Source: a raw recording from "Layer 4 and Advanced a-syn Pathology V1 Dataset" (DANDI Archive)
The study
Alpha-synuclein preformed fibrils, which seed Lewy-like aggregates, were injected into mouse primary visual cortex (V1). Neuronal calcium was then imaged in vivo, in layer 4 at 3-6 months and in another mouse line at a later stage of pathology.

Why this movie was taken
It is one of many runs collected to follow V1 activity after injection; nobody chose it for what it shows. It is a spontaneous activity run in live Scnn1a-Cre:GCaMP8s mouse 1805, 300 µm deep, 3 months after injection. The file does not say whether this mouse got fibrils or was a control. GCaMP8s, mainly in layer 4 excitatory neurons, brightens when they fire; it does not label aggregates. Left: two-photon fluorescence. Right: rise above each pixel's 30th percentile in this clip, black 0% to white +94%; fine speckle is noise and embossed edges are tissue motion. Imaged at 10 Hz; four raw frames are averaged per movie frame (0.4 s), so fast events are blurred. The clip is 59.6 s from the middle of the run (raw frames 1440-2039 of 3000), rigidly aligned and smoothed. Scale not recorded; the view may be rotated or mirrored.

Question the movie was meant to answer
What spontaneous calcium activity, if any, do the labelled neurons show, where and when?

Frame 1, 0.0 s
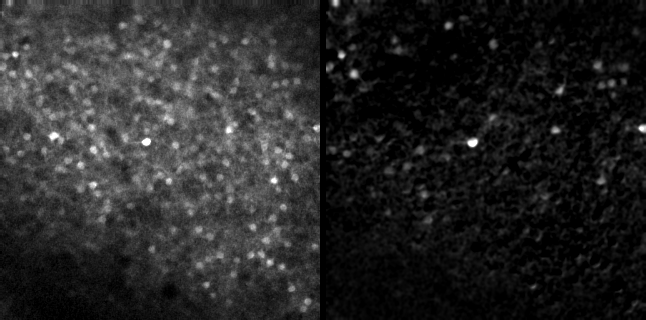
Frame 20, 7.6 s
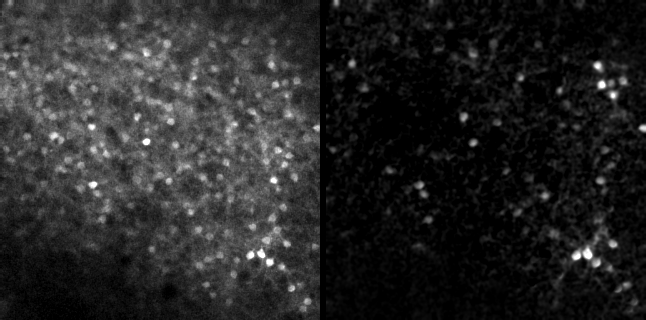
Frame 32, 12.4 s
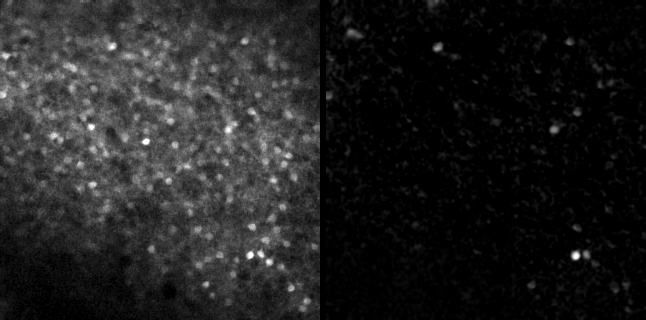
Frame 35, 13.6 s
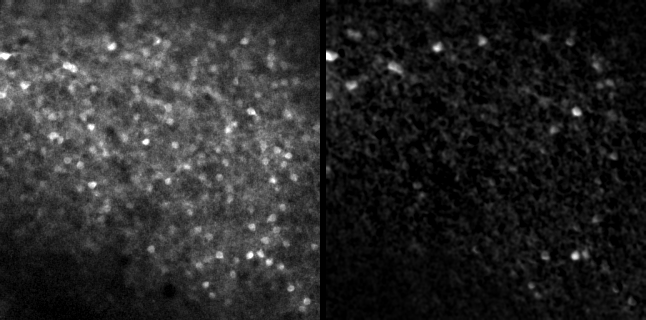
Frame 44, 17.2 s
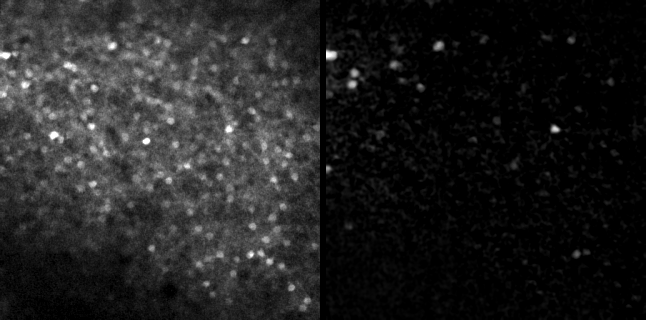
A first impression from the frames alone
Two spatially interleaved ensembles appear to alternate A-B-A within about seven seconds. Frames: set A is raised at 1.6 s, weak or absent at 3.2-4.8 s while set B is brightest, and raised again at 6.8-7.6 s as set B fades. Members of A lie far apart, and an A cell and a B cell that are close neighbours swap brightness. The notes describe some of these cells separately but not the exchange as one pattern. Inference: competing ensembles under shared inhibition, or inputs gated by behavioural state, could do this. The main rival is a small focus shift that brings different somata into the plane, since texture from tissue motion is strong at 0-1.6 s.

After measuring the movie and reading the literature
Two groups of neurons took brief turns firing
In the first ten seconds of this one-minute mouse visual cortex recording, two intermixed groups of neurons lit up in turn (first, second, first again), but later the first group fired alone and then both were active together, so this looks like ordinary sequential group firing rather than a fixed rivalry.

What cannot be tested comes first: with no z-stack, gaze, running or stimulus record, and one minute of a five-minute run, neither the trigger of this pattern nor a mild focus change can be settled.

The exchange the first reader saw is nevertheless there. In the opening seconds six named neurons (A: three close cells, one farther along that side, a touching pair across the field) brighten together, fade while a second scattered group (B) brightens, then brighten again as B fades. The clearest A cells go from 70-91% above baseline at about 1.2 s to -5 to 12% near 4.8 s and back to 64-88%; B cells peak at about 80-105% near 4 s. Two neighbouring somata swap brightness while both stay visible. All 24 of 24 A x B pairs correlate negatively in frames 1-22, though the cells were picked there. More cells follow the A pattern than in any of 1000 shuffles, but the B count is not above chance (p = 0.105). The swap is partial: B cells are still 20-81% up when A returns.

The step from 'took turns' to 'compete' is not supported. At 34.8 s, 6 of 6 A cells rise and 0 of 4 B cells; at 52-53 s, 4 of 6 A and 4 of 4 B are up together. Later, only 8 of 24 pairs are negative and none strongly. Five of six A cells stay above their own quiet level while B fires, so no suppression is seen. A recurs as a group outside the window (p = 0.0125); the full B set does not cohere significantly (p = 0.28).

A focus change is unlikely as the main cause. In quiet parts of the image the similarity to the median frame is the same in A and B (0.9692, 0.9693), although a 10% change in soma brightness or a half-pixel shift would lower it. Against this, quiet pixels share a weak A-minus-B pattern (r = 0.34), two components track it, and the index misses mild blur. Averaging four frames (0.4 s) cannot create an exchange over seven seconds; cutting one minute out of the run could favour a chance order. There is one imaging plane and no projection.

A similar episode occurs in 1 of 5 other movies, in another mouse, where the groups also correlate positively outside it.

The nearest opened paper, PMC11015011, reports paired activation and inactivation of intermixed groups during visual stimulation; PMC8376248 reports recurring spontaneous ensembles. What remains new is one A-B-A order in layer 4-targeted neurons. The treatment is unknown, so no link to pathology is made. The full run with gaze, running and a z-stack would decide.

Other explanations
1. Competing ensembles under shared inhibition, about 8%. For: 24 of 24 pairs negative in frames 1-22; A starts to fall (1.6 s) about when B rises (2.0 s). Against: seen once; A-only event; overlap at 52-53 s; no suppression below rest; 8 of 24 pairs negative afterwards. Slow calcium decay hides when firing stopped, so suppression cannot be measured directly here.
2. Focus shift as main cause, about 5%. The decisive z-stack test cannot be run. For: quiet pixels share a weak A-minus-B pattern (r = 0.34; 97.5th percentile of other times 0.276); two of five quiet-pixel components track A-B (0.58, -0.48); spread over all cells is slightly high (IQR 0.054 against 0.052); frames 1-28 are slightly less like the median frame than the rest (about 0.969 against 0.976). Against: similarity to the median in the same quiet mask is 0.9692 in A, 0.9693 in B, 0.9672 in A's return, and does not follow A-B (r = -0.06). In that mask a 10% random soma-gain change lowers it from 0.967 to 0.955 and a 0.5 px shift to 0.954; but a mild blur raises it (0.969), so mild defocus would be missed. Residual lateral shift is at most 0.55 px. A small contribution is not excluded.
3. Visual, gaze or behavioural input driving differently tuned cells: one possible trigger inside the leading explanation; untested.
4. Fibril effect: untestable, treatment unknown.
5. Display or splice artefact, under 2%: 150 distinct frames, 0.1% saturated pixels, and the exchange is measured in the fluorescence panel, not the baseline-divided one.
6. Excerpting, about 10% and overlapping with the leading explanation: a one-minute clip starting in mid-activity can catch a chance A-B-A order.

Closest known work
Nearest opened: PMC11015011 (passages). Mouse visual cortex; each ensemble event has a coactive 'onsemble' and a selectively inactivated 'offsemble'. Same: intermixed groups with opposite activity. Differs: visual stimulation, 12 mice, inactivation supported by faster calcium decay; here one spontaneous exchange and no shown suppression. Left as new: only an A-B-A order in a run aimed at layer 4.
PMC8376248 (passages opened): recurring ensembles in spontaneous and evoked layer 2/3 activity, tested against circular shifts. Same: recurring groups. Differs: layer, weeks-long tracking; no A-B-A exchange in the passages I read.
PMC8643497 (passages opened): fibril-seeded mice, layer 2/3 somatosensory cortex, raised spontaneous activity and synchrony. Same: fibril model, awake two-photon. Differs: area, layer; no alternation in the passages read.
PMC5095518 (abstract only): V1 model whose mutual inhibition forms competing groups; a model, not data.
PMC7318612 (abstract only): z-motion artefacts as a known problem.

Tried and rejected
- Lasting antiphase: rejected (0 of 24 named pairs below -0.5 after frame 26; in the automatic sets 126 of 126 negative inside the window but 57 of 126 after it).
- B as a cell count above chance: failed (p = 0.105).
- A-B-A scan at a 2.0 s step: failed (p = 0.40).
- Lateral drift: does not follow A-B significantly (r = -0.07 and -0.34 in the first 22 frames; 0.01 and -0.11 over the clip).
- Quiet-pixel components and A-B map as focus proxies: came out partly against my reading. The map's spots lie mostly beside masked cells, but 141 less active somata lie inside the quiet mask, so weak activity and focus cannot be separated.
- Neuropil coefficient: no effect on the result.
- Matching the field to the other mouse 1805 movies: failed.
- My first focus control used the whole field rather than the quiet mask; it was rerun in the same mask.

